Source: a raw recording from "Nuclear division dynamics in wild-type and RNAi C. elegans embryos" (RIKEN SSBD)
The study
A collection of 3D time-lapse DIC recordings of early C. elegans embryos, either wild type or with one gene silenced by RNAi, made to measure nuclear division dynamics.

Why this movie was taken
It is one of the wild-type (N2) recordings, with no gene silenced, and so can serve as a reference for the RNAi embryos. It was not chosen for what it shows and may be uneventful. Imaging is label-free DIC: there is no fluorescent marker, and grey levels reflect optical gradients, not the amount of any molecule. The six panels are six focal planes of the same embryo, 3.5 µm apart, in reading order (left to right, top row then bottom), so a nucleus can pass from one panel to the next. They are single planes, not a projection. 180 frames, 40 s apart, from 0 to 119.3 min; time since fertilisation is not recorded. Scale 0.158 µm per pixel according to the caption; no scale bar or clock is visible in the frames shown. Anterior is not marked. Each frame was shrunk and divided by its median brightness, so overall brightness changes over time are not meaningful. 18 frames are missing and appear black; this is not biology.

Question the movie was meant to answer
When and where do nuclei divide in an untreated early embryo, and how do their number, position and appearance change over time?

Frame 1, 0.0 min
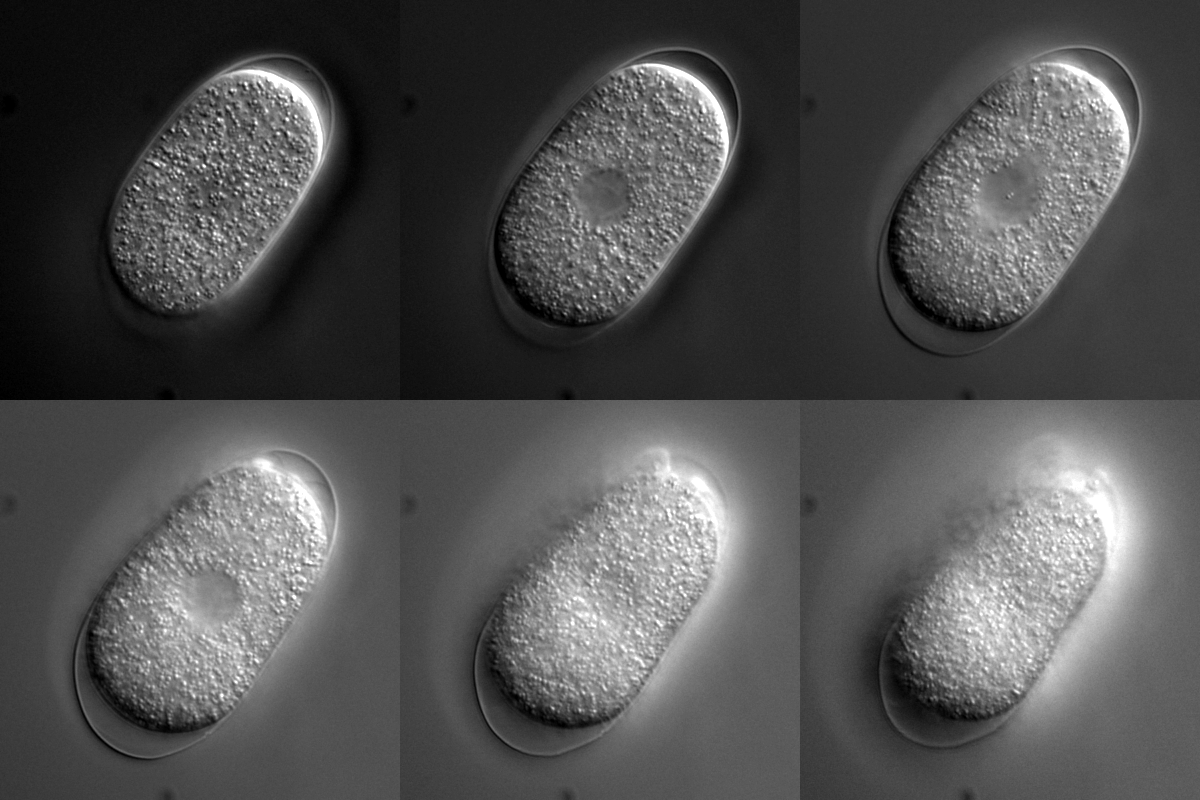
This is a *C. elegans* zygote: one large, yolk-filled cell inside a rigid eggshell, with fluid-filled gaps at both ends. DIC shows nuclei as smooth areas because yolk granules and other organelles are excluded from them. In the wild type, the sperm brings in the centrosomes and sets the posterior end, and PAR proteins then divide the cortex into anterior and posterior domains. The egg and sperm pronuclei meet, and dynein pulling on microtubules centres them and turns the centrosome pair onto the long axis. The spindle is later pulled posteriorly, so division gives a larger AB and a smaller P1, which cycle at different rates. This untreated embryo provides reference timing and positions for RNAi embryos.

The cell is still undivided, with no furrow and one granule-free nuclear region near its centre. That region spans the three middle planes, with distinct discs in the second and fourth and a less sharply bounded clearing holding a few small grains in the third. The two pronuclei have probably met and centred, stacked in depth with their interface between them, shortly before or at mitotic entry. A single plane cannot exclude one large nucleus. The bright body at one end could be a polar body, which would suggest the anterior, but polarity remains unproven until the cell divides.

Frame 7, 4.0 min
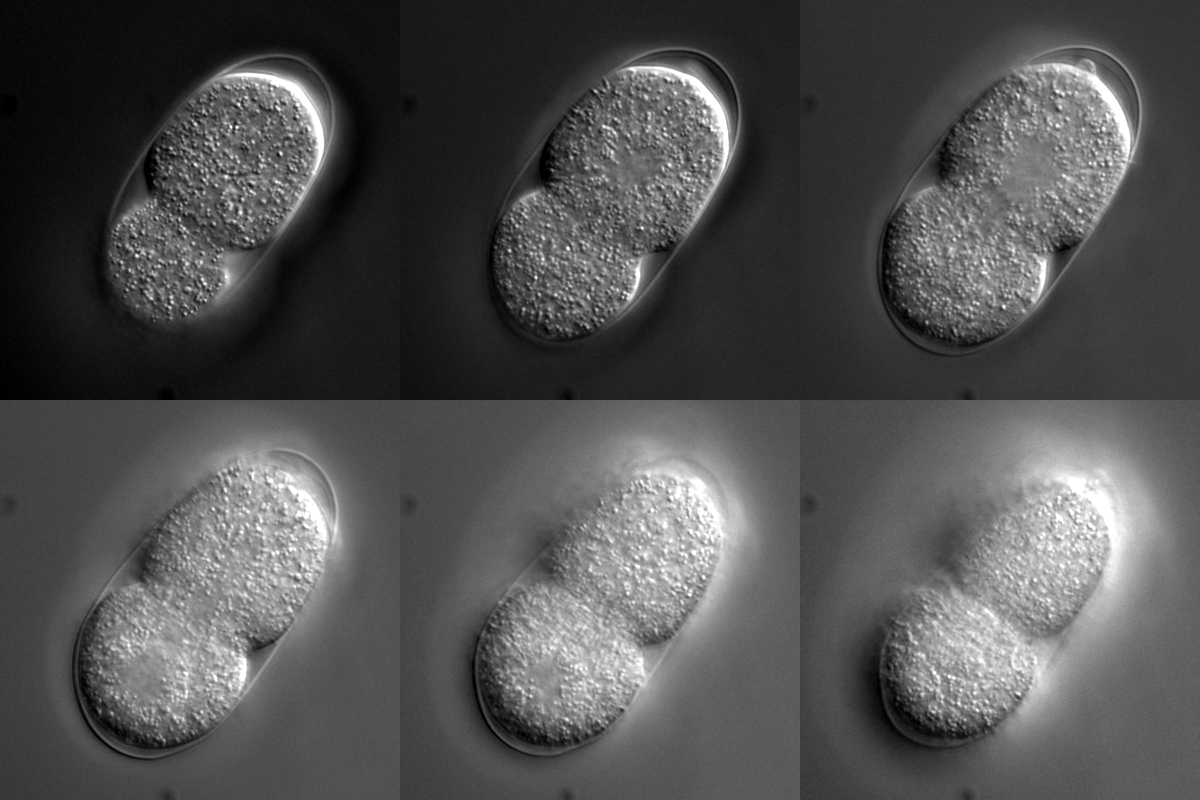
The zygote has gone through mitosis and is pinching in two, which supports the earlier reading that it was at mitotic entry. Its nuclear discs lost their sharp outlines by about 0.7–1.3 min, as expected when the envelope becomes permeable. The clearing stretched along the long axis near 2 min and resolved into two separated areas by 2.7 min, probably anaphase, with dynein pulling the poles apart.

Furrowing began on both flanks around 3.3 min and deepened sharply within 40 s, presumably by contraction of an actomyosin ring positioned by spindle and aster signals. Cytoplasm still appears continuous in some planes, so closure is not proven. The cell beside the possible polar body looks larger, making it probably anterior AB, and the other P1. The division axis is tilted: AB's clearing is clearest in planes 2–3 and P1's in 4–5, so no single plane gives a fair size comparison. These diffuse clearings probably mark aster centres, not re-formed nuclei. P1 now nearly fills its end of the shell, while fluid occupies the furrow flanks.

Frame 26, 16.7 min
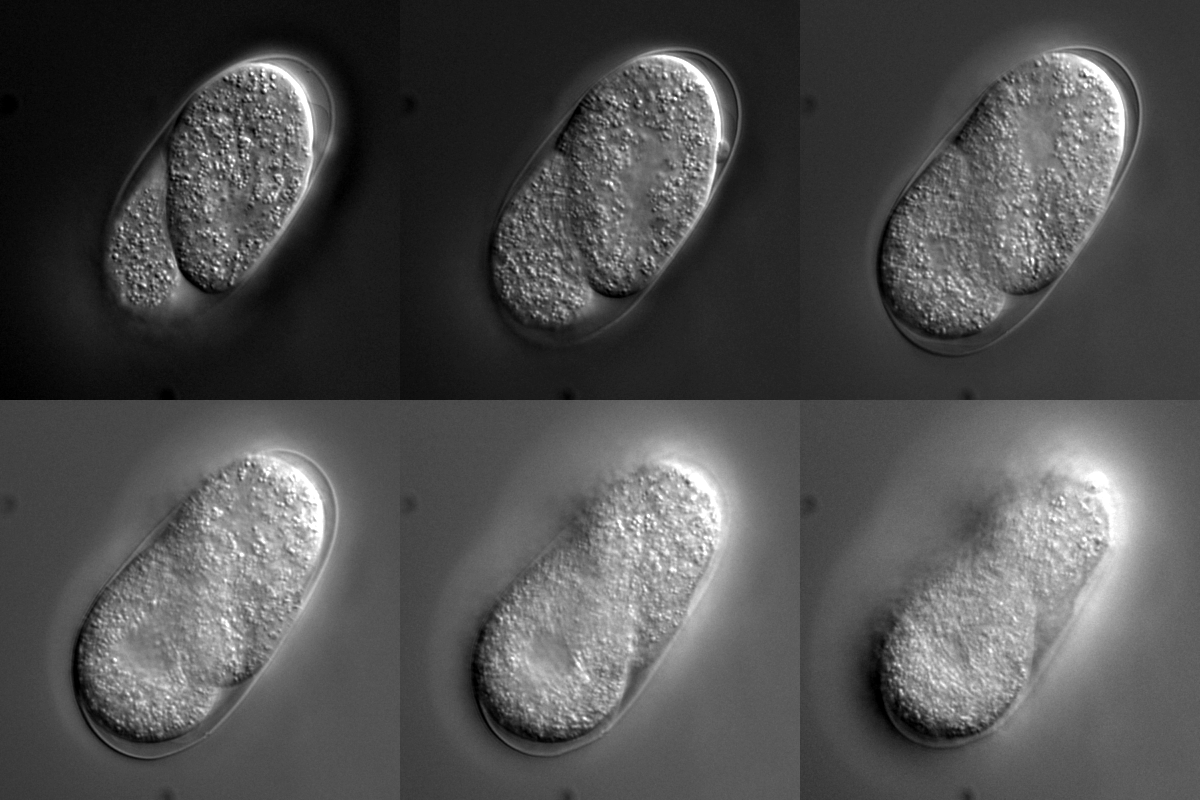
AB has entered mitosis ahead of P1, completing the first asynchronous cell cycle here and strengthening the AB/P1 assignment. The first cleavage had separated the cells by 6.0 min. Nuclei were re-forming by 6.0–8.0 min, AB's near the new contact, and then grew into sharply bounded discs, with AB's nearer its cell centre by 10.7 min. P1's clearing was briefly stretched across the cell at 6.0 min, probably its flattening aster centre.

AB's nucleus had lost its sharp outline by 14.7 min while P1's was still distinct; P1's clearing is now blurred too, suggesting mitotic entry. In other work, this lag reflects PAR-dependent enrichment of PLK-1 and CDC-25 in AB, plus stronger checkpoint delay in P1.

Between 14.7 and 16.7 min AB lengthened and slid alongside P1, its clearing now drawn out along the cell. AB is probably in anaphase, with spindle elongation in the confining shell skewing both cells toward the four-cell diamond. No AB furrow is visible yet.

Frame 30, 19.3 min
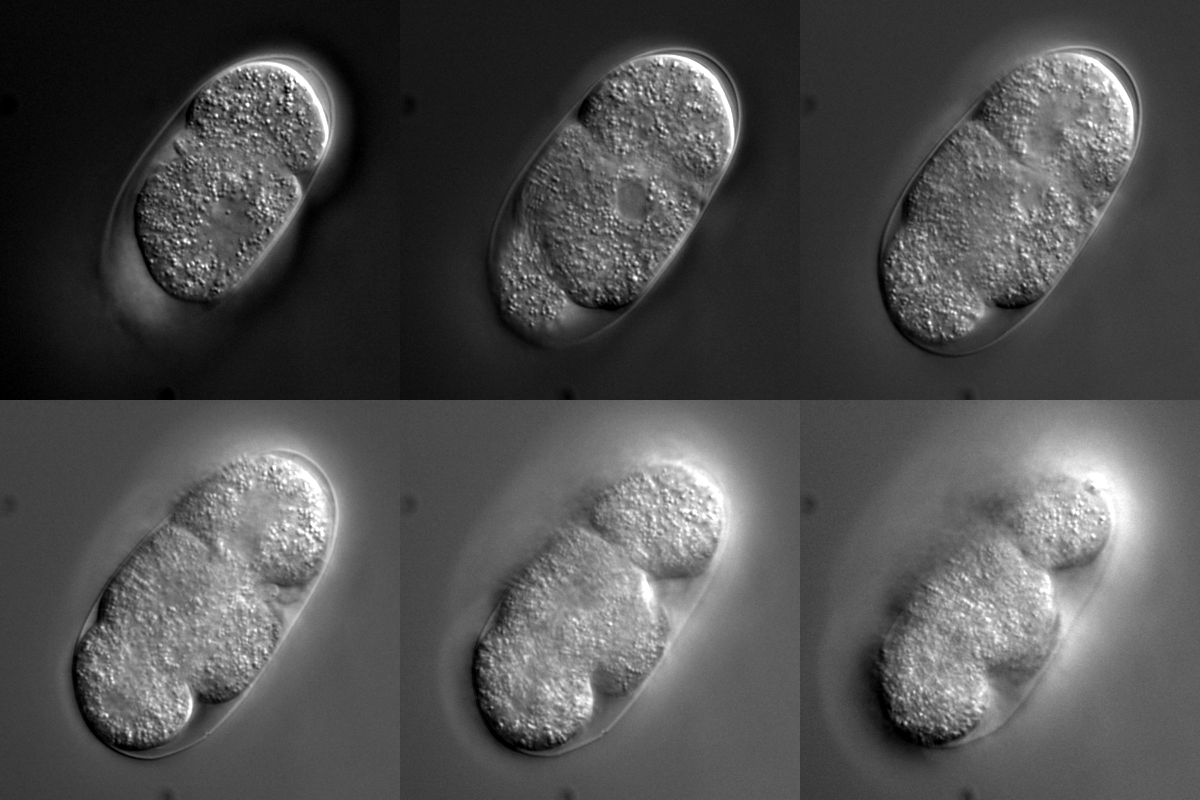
AB has divided, and P1 is now following about 2 min later, carrying the embryo from two cells toward four. AB's furrow first appeared on both flanks at 17.3 min, supporting the earlier anaphase reading, and a boundary crossed much of the cell by 18.0–18.7 min. A small round body seen in the furrow at 17.3 min is probably a polar body. In the daughter lying over P1, presumably ABp, a small, sharply bounded disc has appeared near the new division plane by 19.3 min, so its nuclear envelope is probably re-forming.

P1 stretched along the embryo and then, between 18.7 and 19.3 min, notched toward its outer end, most clearly in planes 4–6. Its spindle therefore probably lay near the long axis, with the smaller outer part becoming P2 and the inner part EMS. Closure is not proven. ABp's displacement over P1 probably marks the dorsal side, with EMS ventral.

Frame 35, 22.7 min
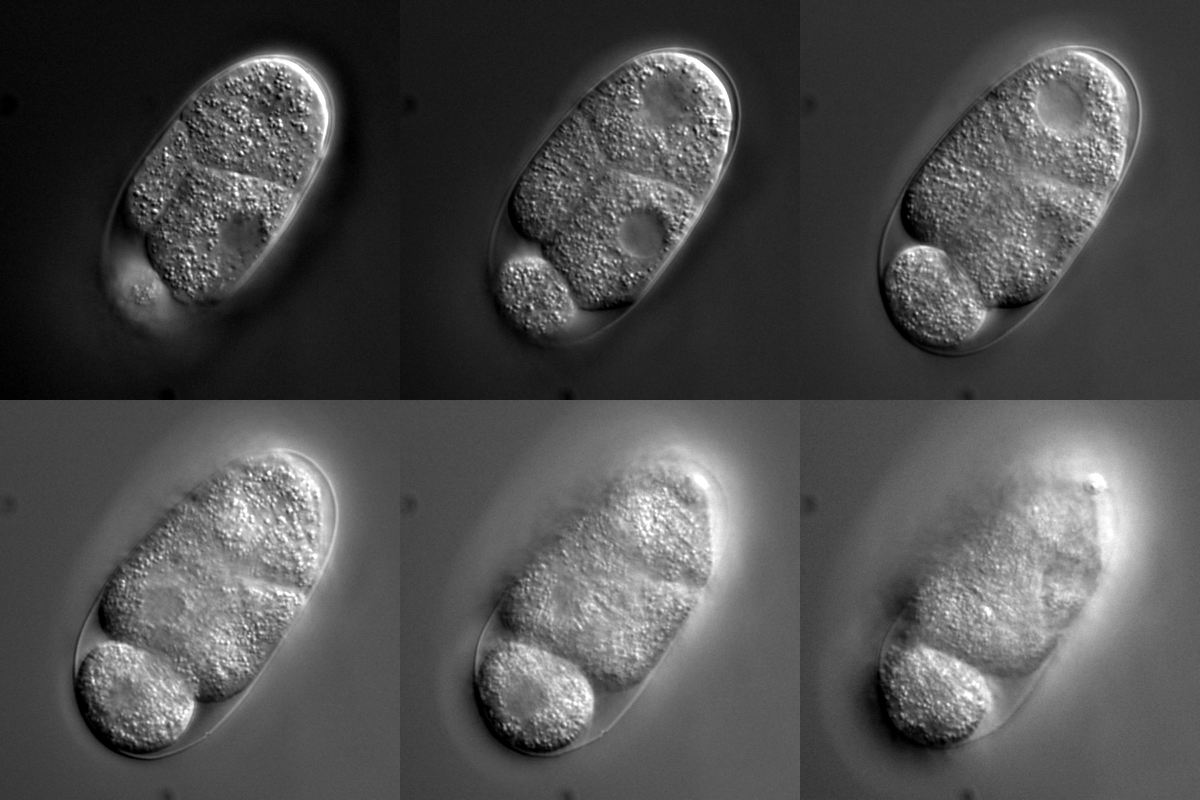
The embryo has reached the four-cell stage: P1 completed its cleavage, and all four daughters are now rebuilding interphase nuclei. P2 was cut off from EMS by a continuous boundary at 20.0–20.7 min and then rounded up as the smaller cell, supporting the earlier P2/EMS assignment. P2's clearing was briefly stretched across the cell around 20.7 min, probably a flattening aster centre, as in P1 earlier.

AB's lead carries into its daughters. ABp's disc widened and moved away from the new division plane, and ABa's irregular clearing became a large, sharp disc nearer the anterior end. EMS and P2 show only small, faint clearings. Nuclear growth probably reflects import through new pores, and the movement probably microtubule-based centring.

By 22.7 min ABa and ABp have flattened together, largely closing the fluid gap between them, probably as cortical tension relaxes and adhesion spreads. P2 also abuts both EMS and apparently ABp; in other work, those contacts carry Wnt and Notch signals respectively, which DIC cannot show.

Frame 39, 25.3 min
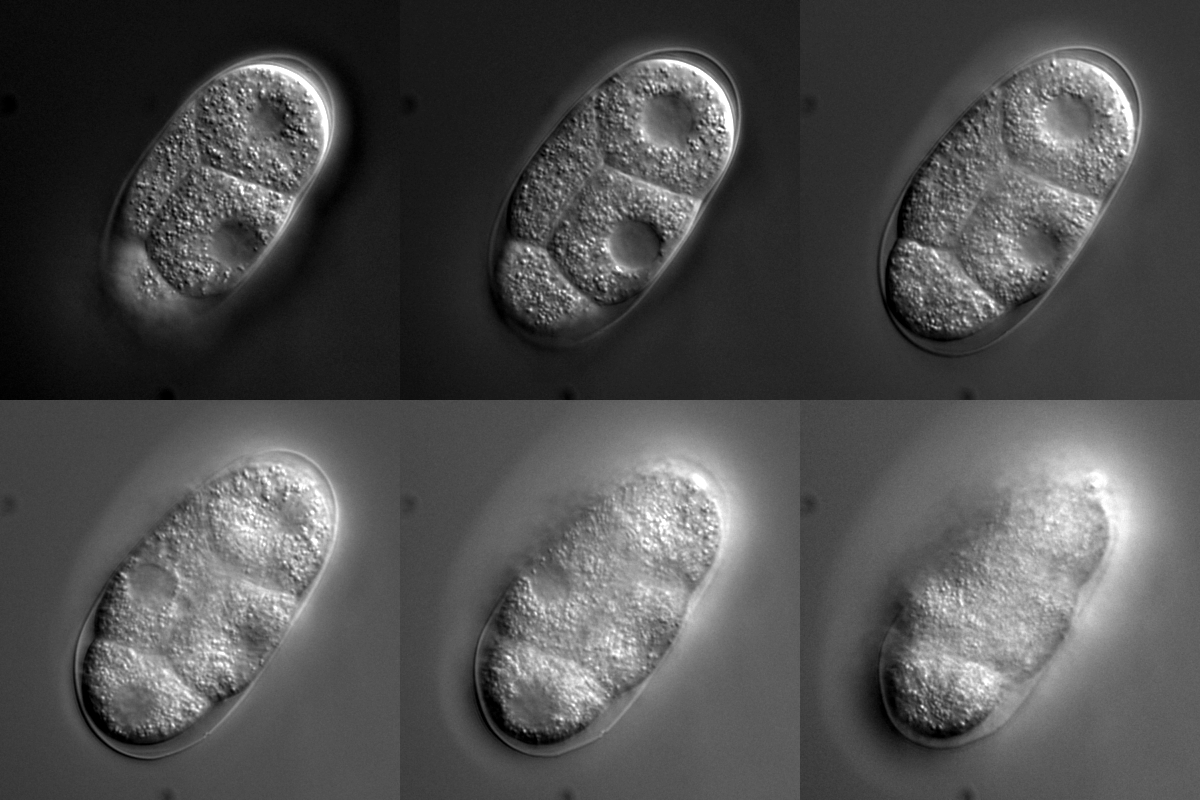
All four cells are in interphase, and the embryo is compacting into a tightly joined diamond. P2 was still rounded at 23.3–24.0 min, with a fluid cleft beside EMS and ABp that was only starting to narrow in the deeper planes. By 25.3 min it had flattened into a wedge against both neighbours, and most of that cleft had closed. Sharp boundaries now meet where the three cells touch, strengthening the P2–ABp contact suggested earlier, while EMS and ABp keep P2 away from ABa in these planes. Falling cortical tension after cytokinesis, with cadherin-based adhesion, probably lets the contacts spread. They would broaden the surface available for the Notch and Wnt signals already mentioned.

ABa's and ABp's nuclei have grown into large, sharp discs. EMS's faint clearing has become a distinct but smaller disc, clearest in plane 4, and P2's remains small and faint in planes 4–5. This order fits the AB daughters' earlier birth, although focus limits size comparisons. No nucleus has lost its outline, so the next mitotic round has not visibly begun.

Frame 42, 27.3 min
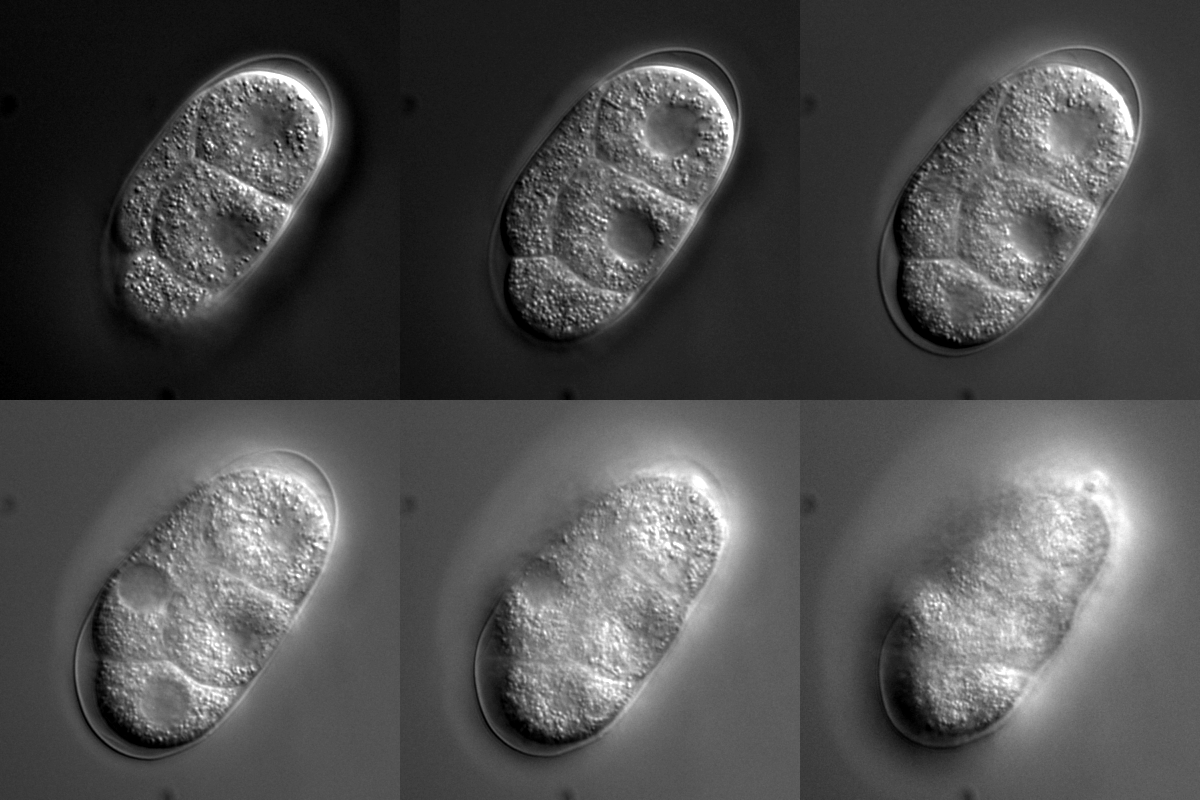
ABa and ABp are probably entering mitosis ahead of their sisters-in-lineage EMS and P2, so AB's early lead persists. By 27.3 min ABa's smooth nuclear disc has a ragged, granular rim in planes 2–3, and ABp's edge also looks softer, as expected when the envelope becomes permeable at the end of prophase. A shift in focus could contribute, and neither cell shows an elongated clearing, so anaphase has not begun. EMS and P2 remain in interphase or early prophase: their discs are larger and sharply bounded in plane 4, consistent with continued nuclear import.

The cells also repacked. P2 now reaches into plane 1 and spreads across the posterior end, its boundary with ABp running more squarely across the embryo and the fluid gap beside them shrinking. ABp bulges more roundly against EMS, and fluid has opened in front of ABa. Mitotic cortical stiffening in the AB daughters, combined with adhesion inside the rigid shell, may drive this.

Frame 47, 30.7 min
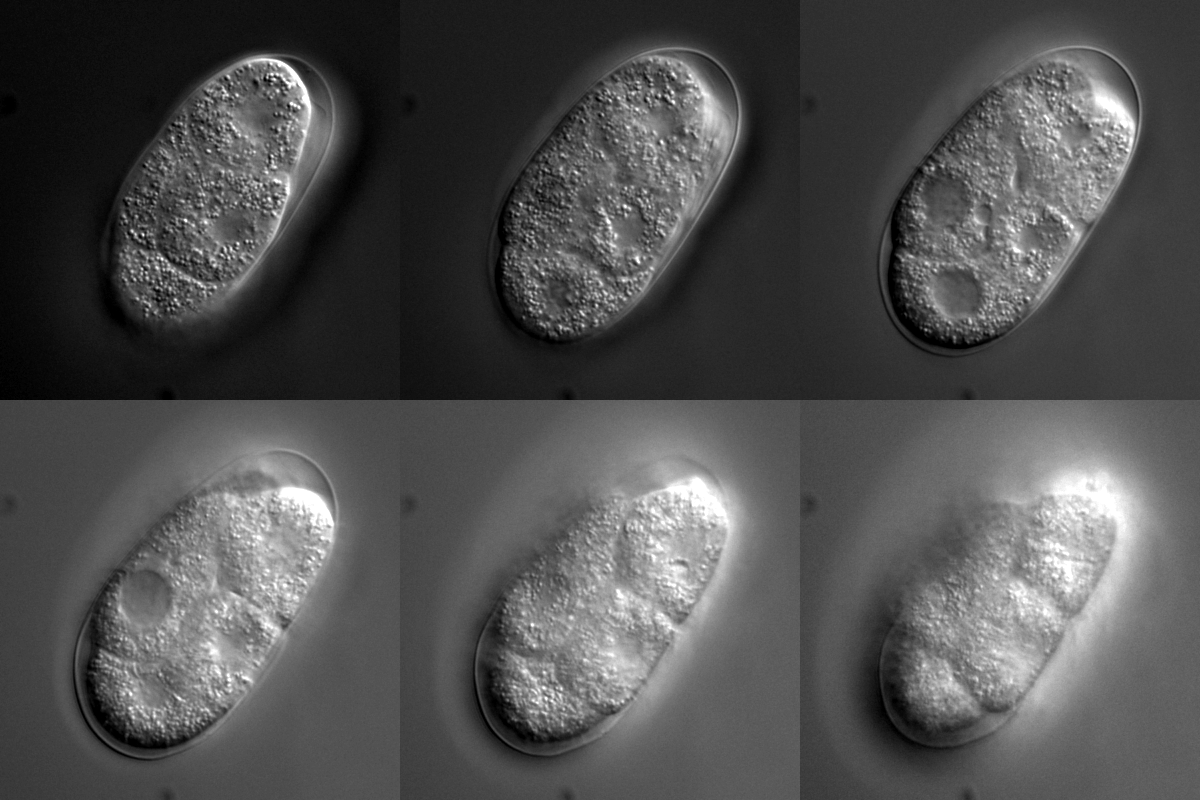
ABa and ABp are dividing together, taking the embryo from four cells toward six, and this supports the earlier mitotic-entry reading. Their clearings blurred and shrank through 29.3 min. Within the next 40 s, separate rounded lobes came into view in planes 5–6, with AB-derived cytoplasm and faint clearings still in planes 1–2. The spindles therefore probably lay largely along the optical axis, the expected left-right direction. Short seams in plane 3 may be furrow membranes, but closure is not proven.

The daughters are also skewed: the shallow pair lies further anterior, while the deep pair has shifted back, opening fluid at the anterior end and crowding P2. This fits the actomyosin-driven chiral skew known in wild type, with the shallow pair probably left (ABal, ABpl), if the images are unmirrored and plane 1 faces the viewer.

EMS and P2 still have large, sharp nuclei, so they lag. P2's moved from plane 4 to plane 3, perhaps because the deep ABp daughter displaced the cell.

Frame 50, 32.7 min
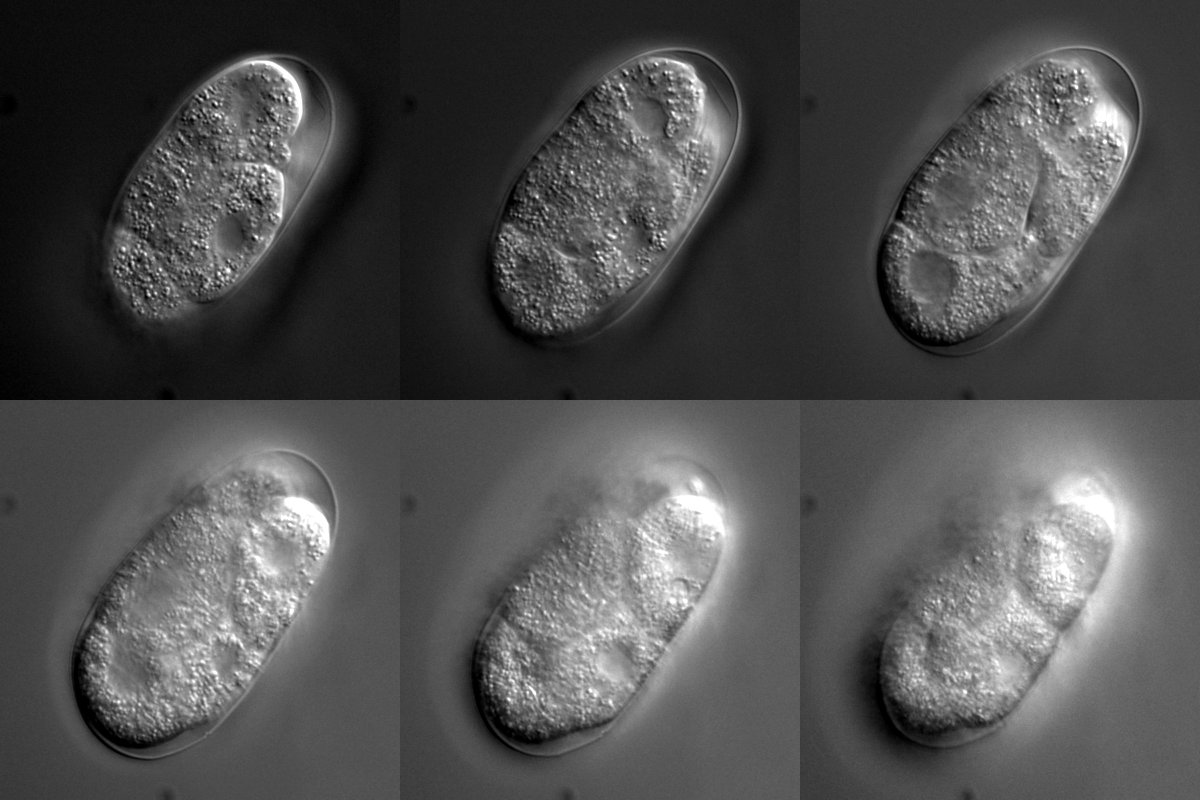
ABa and ABp have finished dividing, so the embryo is now at six cells, and EMS is entering mitosis next. Clear boundaries separate the shallow pair in plane 1, and a long seam between AB-derived cells and EMS has sharpened in plane 3. Nuclei are re-forming in all four AB granddaughters: smooth areas have cleared in planes 1–2 for the shallow pair and in planes 4–5 for the deep pair, supporting the near-left-right spindle reading. The notch between the deep posterior daughter and P2 has flattened, probably as cortical tension falls and contacts spread.

EMS's nucleus was still sharp at 31.3 min but had lost its outline by 32.0 min, leaving a blurred clearing in planes 3–4, probably through nuclear envelope permeabilisation. P2 keeps a distinct nucleus in plane 3, so it lags. In other work, P2's Wnt signal aligns EMS's spindle anteroposteriorly and makes its daughters different; no elongated clearing yet shows that axis.

